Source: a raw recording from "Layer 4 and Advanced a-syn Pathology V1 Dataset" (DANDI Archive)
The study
Alpha-synuclein preformed fibrils, which seed Lewy-like aggregates, were injected into mouse primary visual cortex (V1). Neuronal calcium was then imaged there in vivo, in layer 4 at 3-6 months and in Thy1-jRGECO1a mice at an advanced stage, 11-13 months.

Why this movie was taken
It is one of many recordings collected to follow cortical activity, and was not chosen for its content. It shows a live Thy1-jRGECO1a mouse 11 months after injection; the file does not say whether it received fibrils or was a control. The run is labelled DG, read as drifting gratings; stimulus times are not stored. Two-photon imaging of jRGECO1a, a red calcium indicator in excitatory neurons that brightens when they fire; it does not label aggregates. Left: fluorescence, fixed contrast. Right: same field, dF/F above each pixel's 30th percentile in this clip, black 0% to white +68%; fine speckle is noise and embossed edges are tissue motion. Clip time is 0-59.6 s, 150 frames 0.4 s apart, each averaging 4 raw frames (880-1479 of 1500, 10 Hz). Frames were rigidly aligned (largest shift 1 px) and smoothed in time and space, so brief events are blurred. Bleaching is uncorrected. Scale is not recorded; the image may be rotated or mirrored.

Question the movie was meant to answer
Which cells or processes, if any, change in calcium signal during the visual stimulation run, when, and are the changes isolated or shared across the field?

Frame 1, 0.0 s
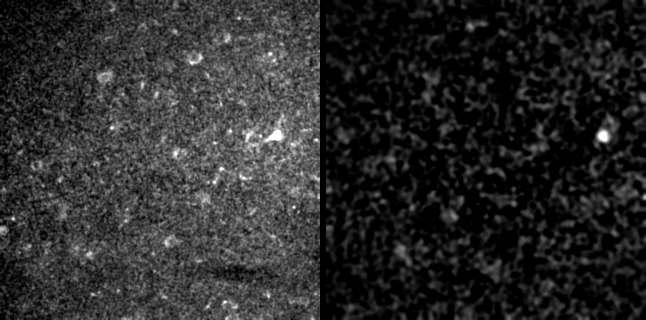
These are excitatory neurons of mouse primary visual cortex, reporting their own firing through jRGECO1a. Spikes open voltage-gated calcium channels, calcium binds the sensor's calmodulin domain, and fluorescence jumps, then falls as pumps and buffers clear the calcium. In V1 of other Thy1-jRGECO1a mice the signal halves within 0.2 s once a response ends [PMC6181368], so a patch that stays bright for a second or more here implies continued firing. In healthy V1, a drifting grating drives the neurons tuned to its orientation and direction, so responses are usually scattered among cells, while arousal or locomotion can shift many together. Fibril-seeded alpha-synuclein aggregates could disturb synapses and excitability, but neither aggregates nor this mouse's treatment can be read here.

Sparse somata stand out from dim neuropil, several as rings because the sensor is largely kept out of the nucleus. Small bright dots may be dendrites or axons cut in cross-section, or sensor stored in lysosomes, which this indicator is known to do in these mice [PMC6181368]. The dark elongated gap is probably a blood vessel or its shadow.

Activity is already uneven. The brightest neuron, a triangular cell with tapering processes, is well above its own baseline at its soma, with a weaker rise alongside, so it has probably just fired a burst. A few soma-sized patches elsewhere, including two in the close-up, are only faintly raised and barely clear the noise. Most of the field is near baseline, so the clear signal is isolated, and its link to a grating is unknown.

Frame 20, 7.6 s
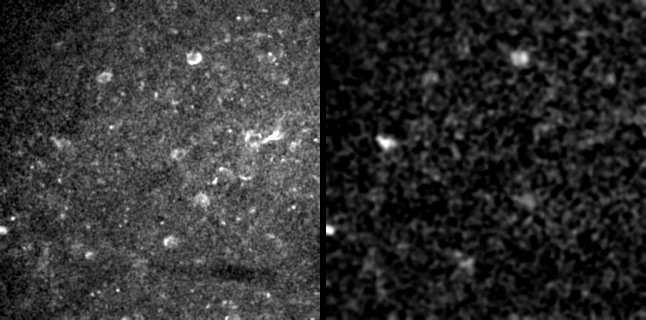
Firing passes from the triangular neuron through a changing handful of other cells, over a background that rises and falls together. The triangular cell's calcium stays high to 1.6 s, nears baseline by 2.4 s as expected once a burst stops, then rises again, to about 45% at 4.0 s and 37% at 6.8 s, probably from two weaker bouts of spikes. A neuron on the far side of the field lights at 0.8-1.2 s and has faded by 2.4 s. A cell cut by the field edge is strong from 2.4 to 4.0 s; around 3.6 s a ring-shaped soma and a small cell near the far corner join it, and a central ring-shaped soma follows at 4.8 s. By 7.6 s another ring-shaped soma, a previously inconspicuous cell and the edge cell are clearly raised together, with fainter rises elsewhere.

This scattered turnover would suit neurons with different tuning, but spontaneous firing fits too. The neuropil is high near 0.8 and 4.4-4.8 s and low near 2.0 and 6.4 s, which could be shared input arriving about every 4 s. The triangular soma looks thinner at 7.6 s, but its width largely follows its calcium signal and fixed structures elsewhere keep their pattern, so it is probably just falling silent.

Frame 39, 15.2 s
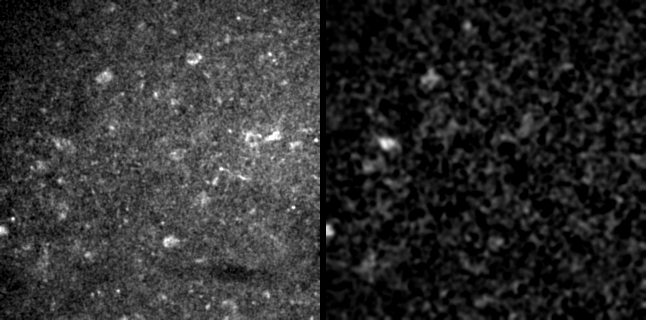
The network falls quiet and then re-engages through different neurons. The discrete responses of 7.6 s are largely gone by 8.8 s, when a diffuse rise fills much of the field. This third shared high follows those at 0.8 and 4.4-4.8 s at a spacing of about 4 s, so the neuropil may be following a regular input. At 10.0 s almost no cell stands above baseline and the background is low everywhere. The edge cell is the first clear one to return, about 40% up at 10.8 s alongside a weaker ring-shaped soma. The triangular neuron follows, weak at 11.2 s and strong from 11.6 to 12.8 s, probably in a sustained burst, then back near baseline by 14.0 s.

At 14.0 s about half a dozen cells rise together, including a cluster of three. Most fade by 15.2 s, suiting brief firing, while the previously inconspicuous cell and the edge cell stay up and another ring-shaped soma rises modestly.

Those two cells were also paired at 7.6 s, which could mean common input, although the edge cell fires without its partner at 3.2 and 10.8 s. A 4 s spacing would suit a repeating stimulus, but without stimulus times grating responses cannot be separated from spontaneous firing.

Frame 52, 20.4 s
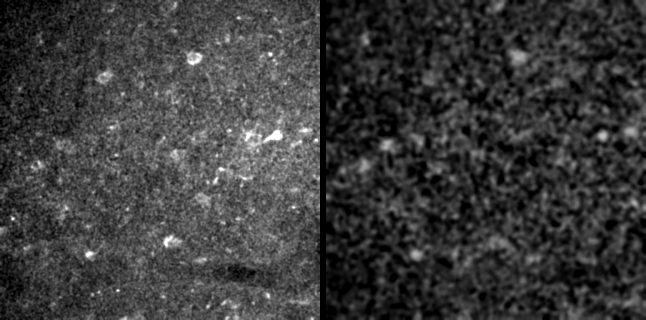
Activity narrows mainly to one repeatedly firing neuron, then spreads to a wider, weaker shared rise. The triangular cell begins to brighten at 16.0 s, is strong at 16.4-16.8 s, falls to about 20% at 17.6-18.0 s, and is strong again from 18.8 to 20.0 s, probably from separate bouts of spikes. Only the edge cell clearly fires alongside, at 16.0 and again at 18.0-18.8 s, between the triangular cell's peaks. Most other somata stay quiet, so this episode belongs to single cells rather than the whole network.

By 20.4 s the triangular signal is falling while the background lifts across the field, by about 10% of resting fluorescence. A ring-shaped soma, the previously inconspicuous cell and a few others rise modestly together. Shared neuropil input, evoked by a stimulus or accompanying arousal, could do this. It falls near the 4 s spacing of the earlier shared highs, though those around 12.4 and 16 s are weak.

The earlier pairing weakens: the edge cell outlasts its partner at 16.0 s, fires alone at 18.4 s, and the partner returns at 20.4 s without it. Independent firing therefore becomes more likely than fixed common input.

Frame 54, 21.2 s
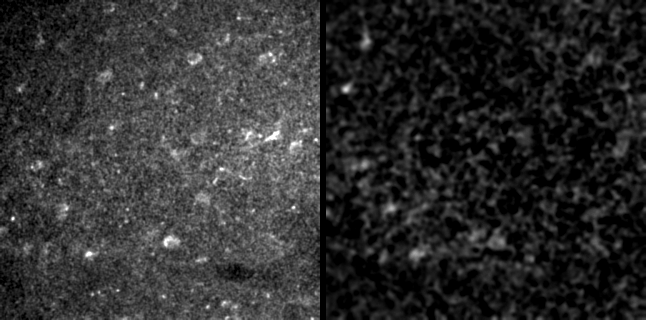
The shared rise collapses, leaving weak signals in a few neurons. The ring-shaped soma that was up at 20.4 s is back near baseline by 20.8 s, and by 21.2 s the surrounding neuropil has lost about half its rise, most clearly through the centre of the field. If this is neural, common input has ended and calcium is being cleared. The steepest drop takes only 0.4 s, which this sensor can follow, since its signal halves within 0.2 s in V1 of similar mice [PMC6181368]. The triangular soma narrows as its own calcium falls from about 45% to baseline, so the narrowing needs no movement of the tissue.

Against this falling background, a flask-shaped neuron strengthens by 20.8 s and remains up, its signal continuing into a thin process that is probably a dendrite. A small spot nearby brightens through 21.2 s, and a few other cells stay modestly raised. Local firing probably explains these, though a slight change of imaging plane cannot be excluded for so weak a signal. The shared component has therefore faded, while the remaining signals are scattered.

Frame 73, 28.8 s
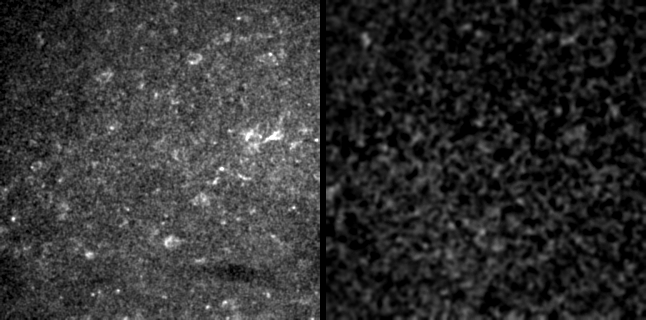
Firing passes through a few neurons in turn, with two weak shared rises in between. A ring-shaped soma is raised at 22.4 s and back near baseline by 23.6 s, when the triangular neuron and the edge cell are strong together. The triangular cell holds its level to 24.8 s and is at baseline by 26.4 s, suiting another sustained burst followed by calcium clearance. The previously inconspicuous cell, also active at 7.6, 15.2 and 20.4 s, then returns: it brightens at 26.4 s, peaks near 60% at 26.8-27.2 s and is gone by 28.8 s. The background is low at that time, but the edge cell is modestly up with it, so the old pairing partly revives and this is not wholly private firing.

The neuropil lifts diffusely at 24.8 and 28.8 s, with few distinct somata. The flask-shaped neuron rises both times and is absent between, so its peaks at 20.8, 24.8 and 28.8 s are 4 s apart, in step with the shared rise. The edge cell also keeps this spacing roughly, with peaks near 15.6, 18.4, 23.2 and 26.8 s. Regularly timed common input, such as a repeating stimulus, fits this better than chance movement of the imaging plane.

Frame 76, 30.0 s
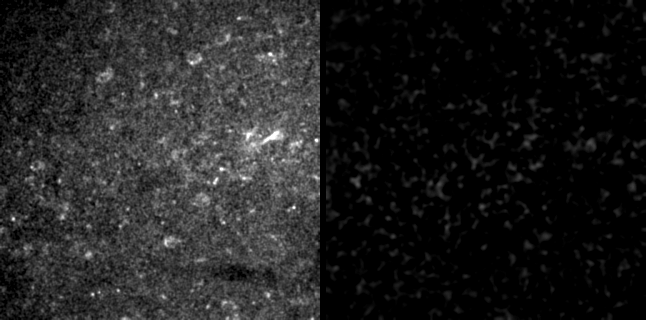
The shared rise drains away and the imaged neurons enter a lull. The neuropil signal weakens at 29.2 s, is sparse by 29.6 s and lowest at 30.0 s. The loss spans the field and no soma brightens to replace it. If the rise reflected common input, that input has probably ended, leaving pumps and buffers to clear calcium from many fine processes. The decline takes about a second, longer than the sensor itself needs, so the input probably tapers off, although temporal smoothing also stretches it.

A patch beside the triangular neuron is weakly raised at 29.2 s and then fades. Several ring-shaped somata remain visible at 30.0 s without a clear rise, so their fluorescence is mostly resting sensor signal, not new firing. A faint crescent at 29.6 and 30.0 s does not clear the noise.

The triangular soma stays narrow and equally bright from 28.8 to 30.0 s, and fixed structures keep their pattern, so neural quieting is the likelier cause. The lull is about 4 s after no comparable low, and cannot be assigned to a gap between gratings.

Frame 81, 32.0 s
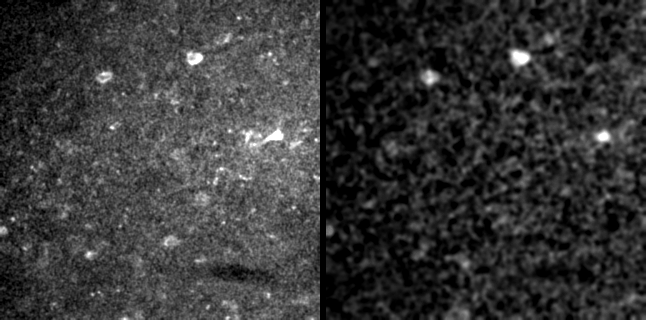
The network leaves its lull as individual neurons begin firing one after another, over a weak shared rise. Cells stay quiet at 30.4 s. The triangular neuron begins at 30.8 s, is strong by 31.2 s and peaks at 31.6 to 32.0 s, probably from a new burst, with a weaker neighbour up alongside it at 30.8 to 31.6 s. A ring-shaped soma starts at 31.6 s and is among the brightest cells by 32.0 s, when a second ring joins it more weakly. A neighbour of the first ring is modestly up at 31.2 and 31.6 s and already fading at 32.0 s.

The triangular soma regains its full outline at 30.8 s just as its calcium starts to rise, so the fuller shape is probably signal filling the cell body. The first ring brightens around a still-dark nucleus without moving, which also favours calcium entry.

The neuropil lifts gradually from 30.8 s, perhaps reflecting common input. A grating or rising arousal could recruit these cells, but their staggered onsets do not identify which.

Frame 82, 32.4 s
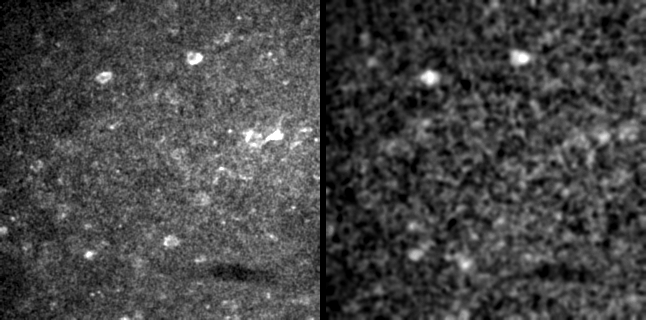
The network's activity broadens: the shared neuropil signal steps up across much of the field while firing shifts among individual cells. The second ring-shaped soma strengthens to match the first, which stays strong, so their calcium transients overlap after staggered starts. A dim soma and a small bright cell in the lower part of the field also rise above the lifted background, suggesting wider recruitment.

The triangular neuron begins to decline, from about 66% to 52%, and stands out less because the tissue around it has brightened. This is a pace that ended or slowed firing easily explains. Its neighbour and processes near the field edge become more distinct, and fine structures across the field start to differ from their usual pattern, so a small tissue movement probably begins here and may add to the diffuse rise. The rings keep their shape and position, making calcium entry more likely for them. Common input, from a grating or arousal, could underlie the shared part. The vessel gap gains only about half as much fluorescence as the tissue beside it, which argues against simple added stray light.

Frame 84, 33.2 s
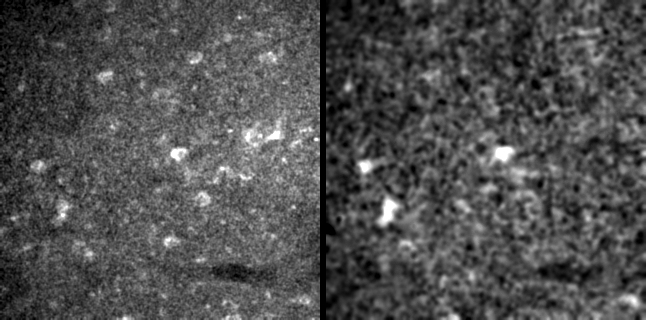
Activity turns over from the two ring-shaped neurons to a new set of cells while the diffuse neuropil rise persists. One ring is near baseline by 32.8 s and the other by 33.2 s. At least three previously quiet somata take over. Two on the far side of the field, one of them elongated and possibly two touching cells, rise weakly at 32.8 s and are strong at 33.2 s. A central ring-shaped soma jumps only at 33.2 s. A cell near the field corner also rises.

The new signals outshine neighbouring somata that are equally visible, and the central cell's outline was already present at 32.8 s, so calcium entry during firing probably drives much of the rise. The rings' quick fading is within reach of this fast sensor once firing stops. However, both rings look blurrier, other resting outlines sharpen and fine structures depart most from their usual pattern, so a focus shift probably contributes to the exchange. The staggered turnover would suit differently tuned neurons, but spontaneous firing remains possible.

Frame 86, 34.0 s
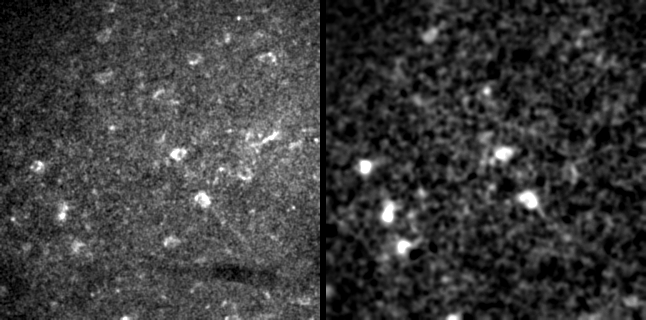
Two more neurons join the recently active group while the shared neuropil signal drains away, leaving at least five strongly raised somata over a low background. The central ring-shaped neuron, the far-side cell and the elongated one all stay high, suggesting continued firing or calcium not yet cleared. A lower neuron begins rising at 33.6 s and is strong by 34.0 s. A central neuron is only faintly raised at 33.6 s, then jumps at 34.0 s along with a thin process leaving its soma. This is probably a dendrite, where back-propagating spikes could admit calcium. The cell near the field corner fades.

Firing therefore outlasts the diffuse rise, so the two need not share one cause. However, the triangular soma thins to a streak, the lower neuron's small bright neighbour disappears and the new process also sharpens in raw fluorescence, so a focus shift probably contributes. The central neuron's resting outline was already visible, favouring real calcium entry there. Overlapping activity could reflect shared grating drive, but coincident spontaneous firing remains possible.

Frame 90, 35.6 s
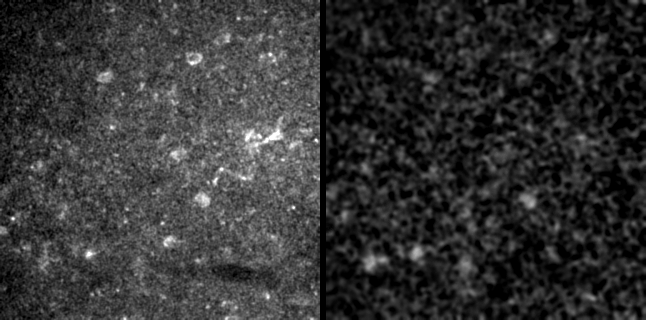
The group of active neurons falls silent one cell at a time, ending in a lull with no clearly firing soma. The central ring-shaped neuron drops first, becoming weak by 34.4 s, and the far-side cell is gone by 34.8 s. The elongated and lower cells fade through 34.8 s and are lost by 35.2 s. The neuron with the thin process lasts longest: the process dims by 34.4 s, while its soma stays strong to 34.8 s and is only faintly raised afterward. Its soma remains in view, so ended firing and calcium clearance are the likely cause. The staggered decline suggests that bursts stopped at different times.

The focus probably shifts again after 34.4 s: the lower neuron's outline is lost as its small bright neighbour returns, so faint new patches there at 35.6 s may not be firing. The triangular soma regains its outline without a clear rise, so it is probably silent. The neuropil stays low, giving no sign of renewed shared input.

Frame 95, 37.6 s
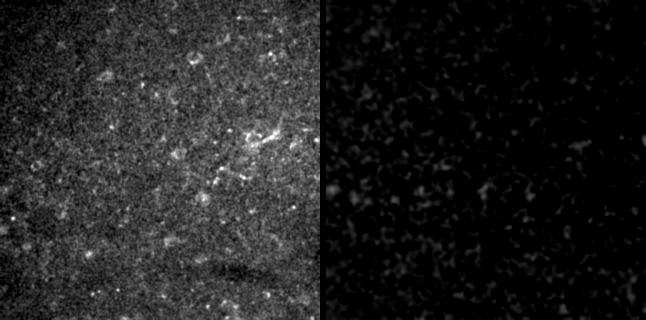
The lull deepens and the network reaches one of its quietest states so far, with no soma clearly firing by 37.6 s. The faint lower patches and the central neuron that fired last fade to the noise by about 36.4 s, probably as calcium clears. A cell cut by the field edge rises at 36.0 to 36.4 s and is gone by 36.8 s, suiting a few spikes. The flask-shaped neuron follows, peaking at 36.8 s and fading through 37.2 s. Its clearest earlier rises were at 20.8, 24.8 and 28.8 s, so it returns on the same 4 s beat, which suggests a regularly timed input to that cell.

The neuropil declines first on the triangular neuron's side of the field, then drops almost everywhere between 37.2 and 37.6 s. Waning shared input probably explains both parts: the sensor's signal can halve within 0.2 s in similar mice [PMC6181368], so even the final step is slow enough for calcium clearance. The triangular soma thins and several rings dim as they lose signal, but fixed structures keep their pattern. A small change of plane cannot be excluded, yet the minimum reads mainly as shared quiet.

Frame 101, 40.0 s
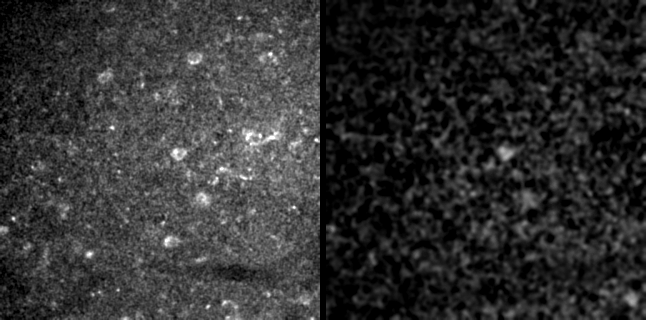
The network leaves its quietest state as a few neurons fire in sequence over a weak shared rise. Neuropil signal reaches its minimum at 38.0 s, lifts across much of the field between 38.4 and 38.8 s, then keeps climbing, perhaps reflecting common input. A cell cut by the field edge is up first, at 38.4 s. A lower soma and a central neuron are clear at 38.8 and 39.2 s, while a cell near the corner peaks around 39.2 to 39.6 s. The lower soma is lost in the background by 40.0 s, just as a second central neuron becomes the brightest.

The lower soma's outline returns at 38.4 s and its dF/F is strong by 38.8 s, while fixed structures keep their pattern, favouring calcium entry. The triangular neuron is at its dimmest and shows no rise, so it is probably silent. The edge cell again leads the shared rise, as at 3.2, 23.2 and 36.4 s, so it may receive the recurring input earlier or respond to a different part of it. The staggered onsets otherwise suggest individual firing, and a grating cannot be inferred from this sequence alone.

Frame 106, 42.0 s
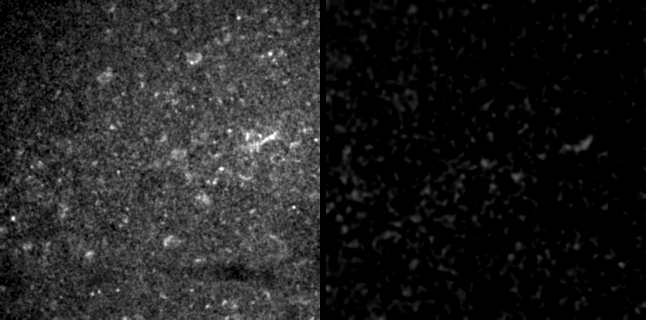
The network reaches a brief peak of co-activity and then drops into another deep lull. The central neuron that was brightest at 40.0 s strengthens through 40.4 and 40.8 s, probably with further spikes. The neuropil lifts with it, peaking at 40.4 to 40.8 s, and a second central soma, a small spot between the two and a patch beside the triangular neuron are raised too. This clustered timing could reflect common input, though independent firing over a shared rise is also possible. The shared peak lands about 8 s after the large one near 32.8 s, on the 4 s beat of the earlier rises.

The decline starts by 41.2 s. The leading neuron is weak then and lost by 41.6 s, while its soma remains faintly visible in place, favouring ended firing and calcium clearance. The neuropil drains over about a second, earliest and deepest on the triangular neuron's side, pointing to waning input. By 42.0 s the triangular soma is at its dimmest and looks thin while its process stays bright. Fixed structures elsewhere are unchanged, so a quiet soma or only a slight local change of plane explains this. The last raised streak follows that process and is weak evidence for firing.

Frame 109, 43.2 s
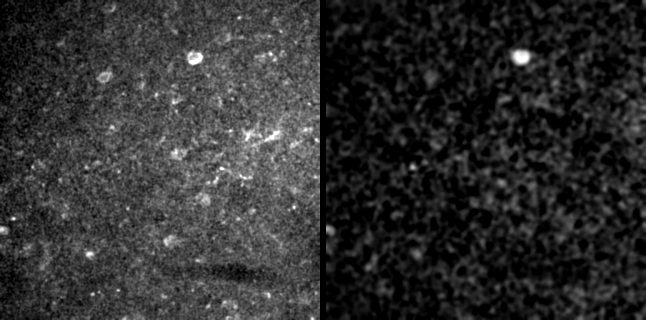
The network leaves this lull as one neuron fires strongly, joined briefly by a second, over a weak shared rise. Two separate ring-shaped somata begin to brighten together at 42.4 s, while the neuropil is still low. They are the same two rings that overlapped at 32.0 to 32.4 s. One is strong by 42.8 s and stays strong at 43.2 s, probably from a sustained burst. The other peaks lower at 42.8 s and is only faintly raised 0.4 s later, suggesting fewer spikes. Their common onset and repeated company could reflect shared drive, but coincident firing is also possible.

The neuropil steps up across the field between 42.4 and 42.8 s and stays raised, so this shared signal follows the somatic onsets. A process near the field centre becomes more continuous, but fixed structures as a whole keep their pattern, so movement probably adds little. The stronger ring keeps its position and dark nucleus while far outshining other visible somata, favouring calcium entry. The edge cell rises modestly, while the triangular neuron shows no clear rise.

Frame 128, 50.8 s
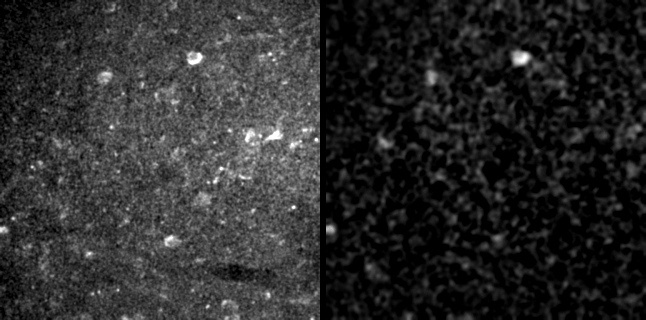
Firing again passes through small sets of neurons, with the two ring-shaped cells of 43.2 s returning twice. The dominant ring is near baseline by 44.4 s, so its burst has probably ended. The small bright cell and one near the field corner are up at 45.6 s. By 47.2 s the small bright cell has faded, and a central ring-shaped soma and a cell beside the triangular neuron are up, the latter reaching about 60% at 47.6 s. The dominant ring rises with them, to about 45% at 48.0 s, with its partner weakly up at 47.2 to 47.6 s. The triangular neuron also rises modestly, to about 33%, its first rise since 32.0 s. Little clears the noise at 49.2 s.

Both rings are strong at 50.0 to 50.4 s, and at 50.8 s the dominant one is still high as its partner fades and the edge cell climbs. Repeated common input now looks more likely, since the rings have overlapped at 32.4, 42.8, 47.6 and 50.4 s, though their amplitudes and exact timing differ. The dominant ring keeps its dark nucleus and place, favouring calcium entry. The neuropil stays low at 50.8 s, so these rises are not field-wide.

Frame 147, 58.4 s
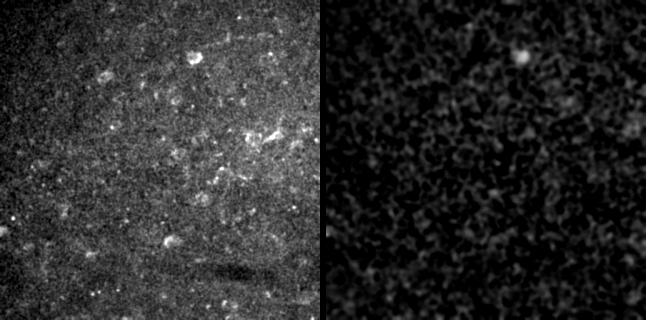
The network passes through a quiet stretch of several seconds, then the dominant ring-shaped neuron fires again, with its partner briefly alongside. Its calcium is near baseline by 52.0 s, while the edge cell, which peaks at 51.2 s, stays raised to about 53 s and a faint patch at the far field edge lasts to 53.2 s. Almost nothing clears the noise at 54.4 s. A slight diffuse lift at 56.0 s, with weak rises in the edge cell and a bright lower soma, is gone by 57.2 s. The triangular neuron keeps its full outline for most of this stretch with at most a faint rise, so it is nearly silent.

The ring starts at 57.6 s, peaks near 55% at 58.0 s and is already falling at 58.4 s. Its former partner rises with it to about 30% at 58.0 s and is nearly gone 0.4 s later, so common input to this pair remains plausible, while the edge cell is only faintly up at 58.4 s. The ring was visible in place throughout its silence, and fixed structures keep their pattern, favouring calcium entry from a new, smaller burst. The accompanying neuropil lift is slight.

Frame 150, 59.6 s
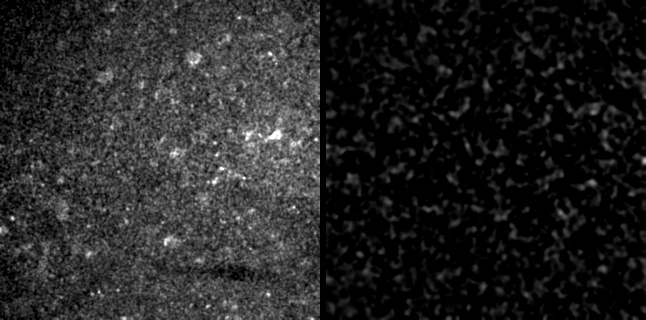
The network ends the clip in another lull, after firing passes briefly from the dominant ring-shaped neuron to one other cell. The ring's calcium is only faintly raised by 58.8 s and lost in the noise by 59.6 s, though its soma stays visible, so its small burst has probably ended. As it falls, the bright lower soma rises at 58.8 s, is weak at 59.2 s and gone by 59.6 s, suggesting a few spikes. This handover is sequential, giving no sign of a common burst.

The slight neuropil lift drains too, leaving no soma strongly raised. The triangular neuron's compact outline returns as its soma brightens faintly, by 15 to 20% at 59.2 s, so it may fire a few spikes at the end. A spot at the field edge is too small to call a firing neuron.

Across the clip, mostly scattered cellular firing overlaps weaker shared rises. The shared rises, the edge cell and the flask-shaped neuron tend to recur about every 4 s, as a repeating stimulus could impose, but no event can be assigned to a particular grating or to alpha-synuclein pathology.

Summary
Excitatory V1 neurons report spiking here through jRGECO1a: spikes admit calcium, the sensor brightens, and the signal decays as calcium is cleared. Through the clip, small, changing sets of neurons fire over a weak, fluctuating neuropil signal that tends to rise about every 4 s. The triangular neuron dominates early, with probable bursts at 0, 12.0, 16.8, 18.8-20.0, 23.6-24.8 and 31.6-32.0 s and weaker rises near 4.0, 6.8 and 47.6 s. A cell cut by the field edge fires in most 4 s periods, and other cells rise around 7.6 and 14.0 s. After a lull at 30.0 s, activity is broadest at 32-34 s: two ring-shaped neurons give way to at least five strongly raised somata, which fall silent one by one by about 35.6 s. Deep lulls near 38 and 42.0 s flank a smaller sequence around 38.4-41 s. The two rings then return together, the stronger one at 42.8-43.2, 48.0, 50.4 and 58.0 s. The clip ends quiet. Fixed structures change their pattern clearly only at 32.4-35.2 s, so tissue movement may distort the turnover then. Elsewhere the triangular soma's thinning mostly follows its own calcium signal.

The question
The movie answers this largely. Individual somata clearly change, mostly in isolation or in small, staggered groups: the triangular neuron at 0 s, and a central ring-shaped neuron with two far-side somata at 33.2 s. A thin process, probably a dendrite, joins its soma at 34.0 s. Weaker changes are shared across the neuropil, with rises near 0.8, 4.6, 8.8, 20.4, 24.8, 28.8, 32.8 and 40.8 s, spaced at about 4 s or multiples of it, and minima near 6.4, 30.0, 38.0 and 42.0 s. The edge cell and a flask-shaped neuron share this 4.0 s period, the edge cell peaking about a second earlier than the neuropil. The same period appears in all four other grating recordings examined, from this and three other mice, but not in the one spontaneous recording, so it probably reflects the repeating stimulus cycle. Stimulus times are still missing, so no single response can be tied to a grating direction or separated from arousal, and nothing here reports alpha-synuclein pathology.

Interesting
1. A 4.0 s rhythm runs through the neuropil and a few cells: the flask-shaped neuron peaks at 20.8, 24.8, 28.8, 32.8 and 36.8 s, and the edge cell keeps the same period for most of the clip. Residual tissue shift does not show the rhythm, and the vessel gap gains less than the tissue around it, which argues against movement or simple stray light. Confidence is moderate to high for the rhythm and moderate for a stimulus cause, because only one spontaneous recording was compared. Logged stimulus times, and the same mouse viewing a blank screen, would test it.

2. The leading neuron changes. The triangular cell bursts repeatedly until 32.0 s, then shows only a weaker rise at 47.6 s and a faint one at the end, while a ring-shaped cell recurs from 42.8 s, usually with the same partner. Different tuning, adaptation or a change in brain state could explain this. Confidence is moderate. Repeated trials with logged gratings and volumetric imaging would test it.

3. Somatic firing and neuropil signal partly dissociate. Firing outlasts the diffuse rise at 34.0 s, and two somata begin before the neuropil step at 42.4-42.8 s. Neuropil may therefore reflect inputs or processes not shared by these cells. Confidence is low to moderate; unsmoothed traces with a calcium-insensitive reference channel would help.

